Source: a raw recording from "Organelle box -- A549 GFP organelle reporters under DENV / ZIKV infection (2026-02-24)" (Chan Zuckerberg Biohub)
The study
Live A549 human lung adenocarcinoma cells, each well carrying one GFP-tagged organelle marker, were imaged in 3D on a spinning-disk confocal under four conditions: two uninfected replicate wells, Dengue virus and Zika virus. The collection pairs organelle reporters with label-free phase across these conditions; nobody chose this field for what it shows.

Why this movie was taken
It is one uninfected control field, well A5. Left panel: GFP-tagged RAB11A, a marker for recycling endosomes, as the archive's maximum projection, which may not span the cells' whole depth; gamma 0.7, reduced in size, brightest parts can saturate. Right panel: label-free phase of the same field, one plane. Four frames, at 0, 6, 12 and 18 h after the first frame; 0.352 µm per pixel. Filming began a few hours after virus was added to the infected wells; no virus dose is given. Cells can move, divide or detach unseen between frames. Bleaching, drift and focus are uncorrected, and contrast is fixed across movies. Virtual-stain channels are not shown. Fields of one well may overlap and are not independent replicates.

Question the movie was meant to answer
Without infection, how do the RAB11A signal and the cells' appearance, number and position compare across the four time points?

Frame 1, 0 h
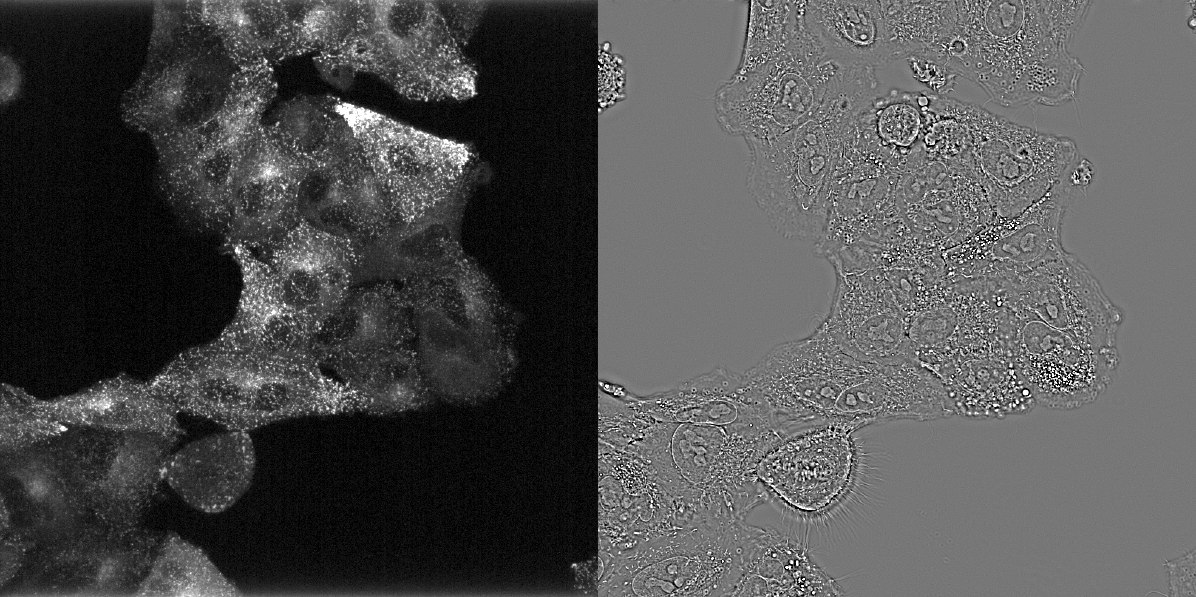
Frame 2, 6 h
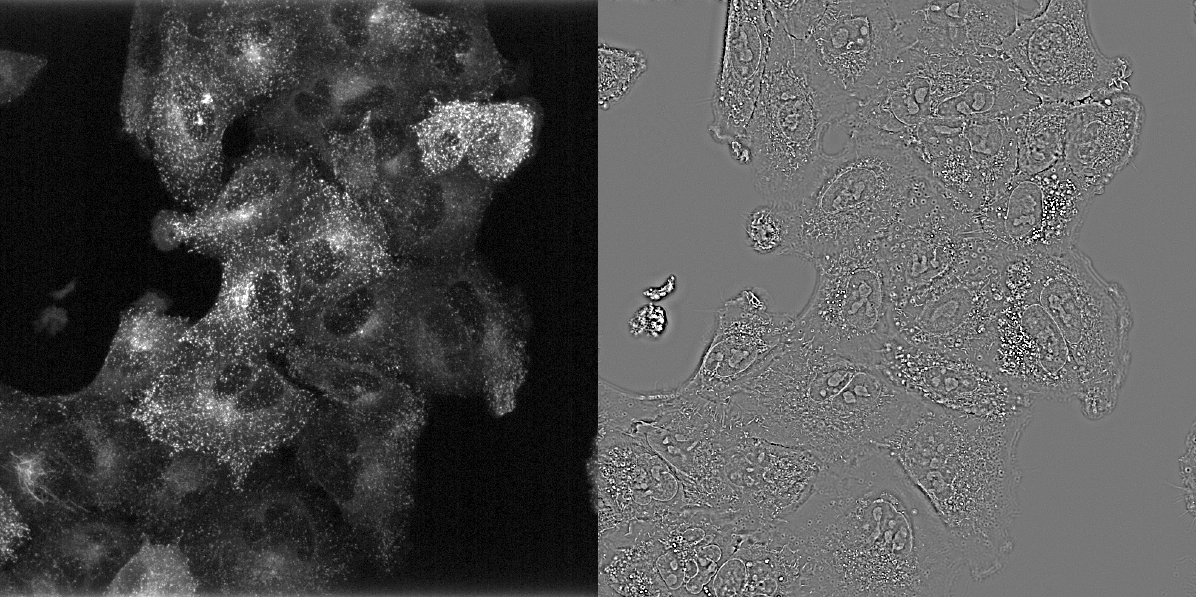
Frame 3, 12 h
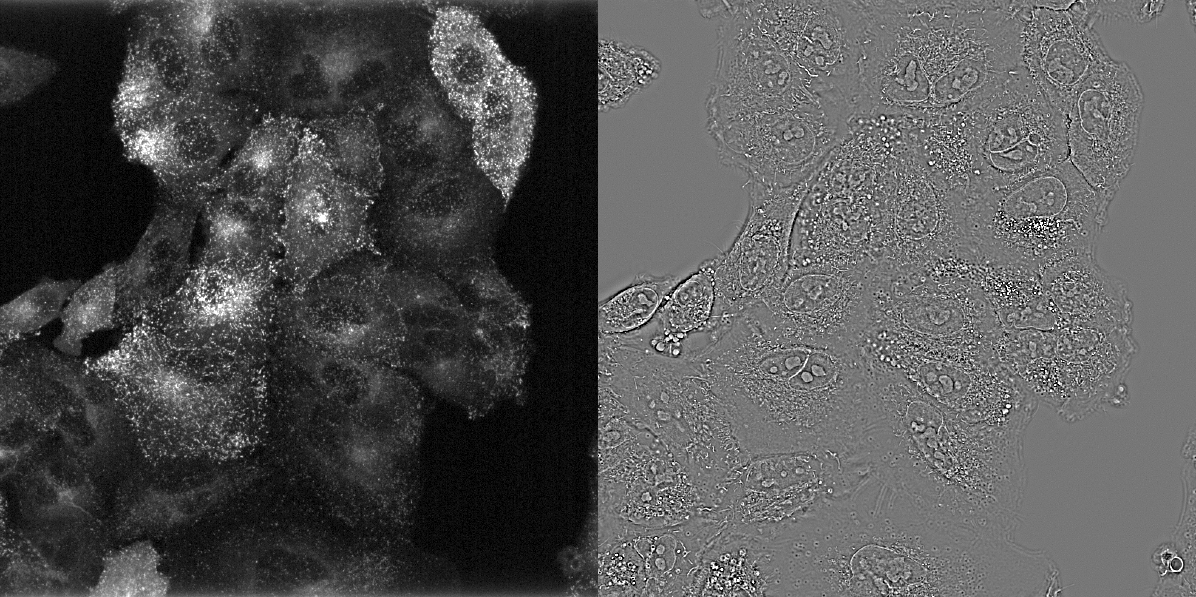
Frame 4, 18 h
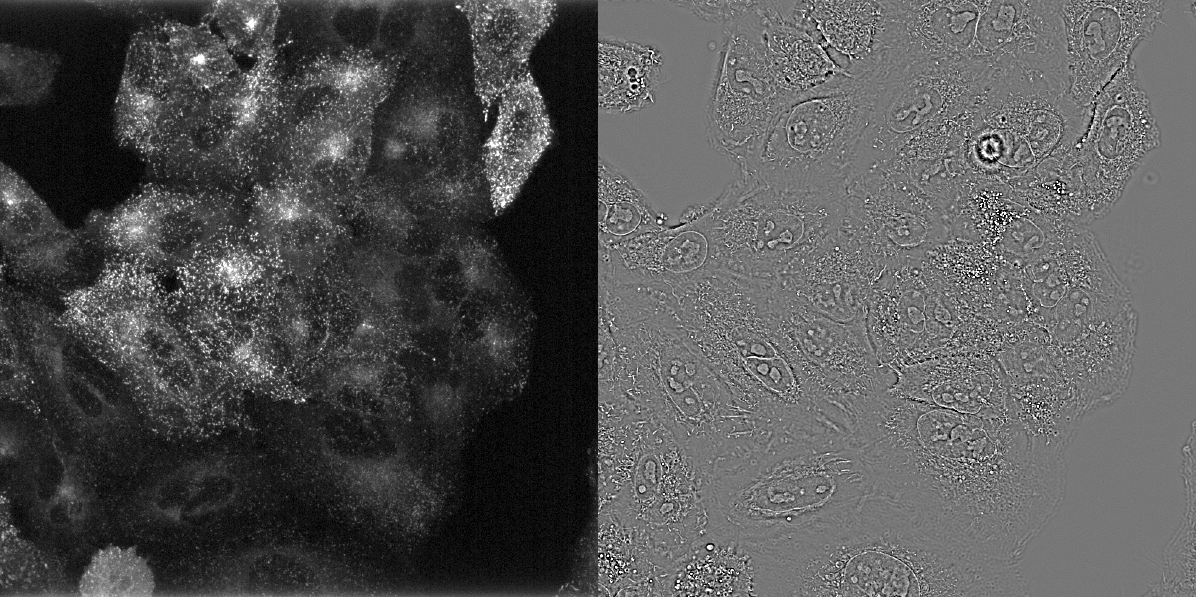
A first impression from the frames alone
Coarse RAB11A puncta line the borders of one cell at 12 h only. Seen: at 12 h one moderately bright cell has large puncta strung along much of its outline, on two sides, as well as a ring-like cluster with a bright spot near the nucleus. Other cells mostly scatter fine puncta, and no comparable outline is evident at 0, 6 or 18 h. RAB11 is known to deliver cadherins to contacts. Guess: a transient burst of delivery to, or docking at, a contact being rebuilt. A border that is retracting or thickened could also concentrate puncta. Coarse phase-visible vesicles occur in the same area at 12 h, so a stressed or secretory state is possible.

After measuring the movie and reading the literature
Recycling vesicles line one uninfected cell's edge
In an uninfected lung cancer cell seen at 12 hours, large recycling vesicles really do line parts of the edge, the only one of 12 cells or cell pairs measured in this field to pass two tests on its own, but two cells in another uninfected well also pass, so ordinary variation between cells is the likeliest, though unproven, reason.

What cannot be shown comes first. Frames are 6 h apart, so the cell cannot be followed and 'transient' is untested. There is no cadherin or membrane marker, so contact delivery is untested. GFP is a maximum projection, so depth is unknown.

RAB11A marks recycling endosomes, which return membrane proteins to the surface. One uninfected A549 cell at 12 h has large puncta along its left border, apex and right-hand corners, and a bright juxtanuclear cluster. Corrected for the brightness step at its edge, edge puncta are 1.96 times as bright as interior puncta and coarse ones 3.32 times as dense. The same outline at 185 other positions gives 95th percentiles of 1.49 and 2.18; one position reached the target on each measure. The result survives 58 of 60 jittered outlines, and removal of apex and corners (1.60/2.78). Mean intensity and all-spot density show no special enrichment (1.02 and 1.16): the effect is confined to bright, coarse spots.

Among 12 outlines in this field, only the target passes both limits on its own. The touching neighbour passes (2.17/2.83) only with the shared border; without it, 1.44/2.36. A rounded 0 h cell passes on coarse density alone (1.37/2.89). The other nine fail. So the reader's 'one cell' largely stands here.

Elsewhere, two of three usable outlines in another uninfected well pass: one robustly (1.83/3.95), one less so (1.59/2.43, 55% of jitters). A Zika-well cell is borderline (1.50/2.60, 30%), and one in the same well as the target is contaminated by bright neighbours. None of three in the remaining two movies passes. In all, 6 of 24 outlines pass both limits, 4 one and 14 neither. Cells were chosen by eye, so these are not frequencies.

The pattern is thus uncommon among measured cells but not unique. I favour ordinary variation in the peripheral recycling pool (65%, inferred). A drawn-in edge is possible, since contrast peaks at apex and corners, but tips do not account for all of it. Phase shows no matching ridge or granules (r=0.012), a weak test in one plane. Projection could merge puncta from overlapping edges; inside-only spots still pass (1.97/3.98), which rules out neighbours lying clear outside, not overlap in depth.

No paper accompanies the record. The nearest opened paper describes higher Rab11 at MDCK cell borders (PMC5612732); HeLa work describes a peripheral, tethered pool. What is left is an A549 example of unequal lining, not a new mechanism.

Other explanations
1. Burst of delivery or docking at a contact being rebuilt: about 10%. For: Rab11 can line contacts, and the enrichment survives removal of apex and corners (1.60/2.78), so contact sides take part. Against: no junction marker or dynamics, patchy lining, no rebuilding seen. Not tested.
2. Retracting, folded or thicker edge as main cause: about 12%. For: pointed corners, dark GFP gaps on the left, highest contrast at apex and right corners; a strong repeat is a small spiky cell. Against: enrichment survives without tips; no phase ridge and edge-spot/phase correlation r=0.012, weak because phase is one plane.
3. Neighbour's puncta, or puncta above or below, merged by projection: about 8%. Coarse spots near the outline: 8 at -6 to -2 px, 16 at -2 to 2, 23 at 2 to 5. Inside-only spots still pass (1.97/3.98), so neighbours lying clear outside do not explain it; overlap in depth is not excluded.
4. Stress or secretory vesicles: about 3%. Coarse phase vesicles sit mostly in the left neighbour and do not match edge spots.
5. Saturation, display or tracing artefact: about 2%. Target saturation 0.8%, 58 of 60 jitters pass, 14 of 24 outlines fail both limits.

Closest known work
Nearest: PMC5612732 (passages read). MDCK cells expressing Rab11wt-DsRed and Rip11-GFP are described with higher levels of both at cell borders; in Drosophila, active Rab11 accumulates at adherens junctions and Rab11/Rip11 dots lie near them. Same: Rab11 puncta at borders. Differs: other cell types, overexpression or an active mutant, not a few cells among many. Left as new: only an example in A549 of patchy, unequal lining among uninfected cells.
PMC4571095 (passages read): HeLa; Rab11-positive vesicles reach the periphery and are tethered by exocyst; blocking fusion accumulates transferrin at edge and tips; about 10% of control cells have tip signal. Differs: cargo, not RAB11A; not contacts.
PMC5739595 (passages read): A549; the Rab11 effector RCP controls N-cadherin. The passages read do not describe border-lined Rab11.
PMC8091128 (passages read): Rac1-PAK1 regulates Rab11 in E-cadherin junction loss in keratinocytes; mechanism lead only.
PMC3383995 (abstract in search only, not opened): Rab14/Rab11 and N-cadherin junctions in migrating cells.

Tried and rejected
Mean intensity and all-spot density did not separate the target from ordinary cells (edge/interior 1.02 and 1.16, against 1.11 and 1.15 in an ordinary bright cell). This counts against the reading: the effect is in bright, coarse spots only. An uncorrected coarse-spot ratio was above 1 in all 11 cells traced (2.06-5.17; target 3.63), because of the step at cell edges, so step correction was added. Sixty synthetic edge spots raised it only from 3.63 to 4.05, so sensitivity is modest. My earlier claim that the neighbour independently repeats the pattern was withdrawn after a check, and the ZIKV repeat was downgraded. One 'other2 f1' outline fitted no cell and is left out. Null positions overlap and mix interiors with edges, so 1 of 185 is descriptive, not a p-value.

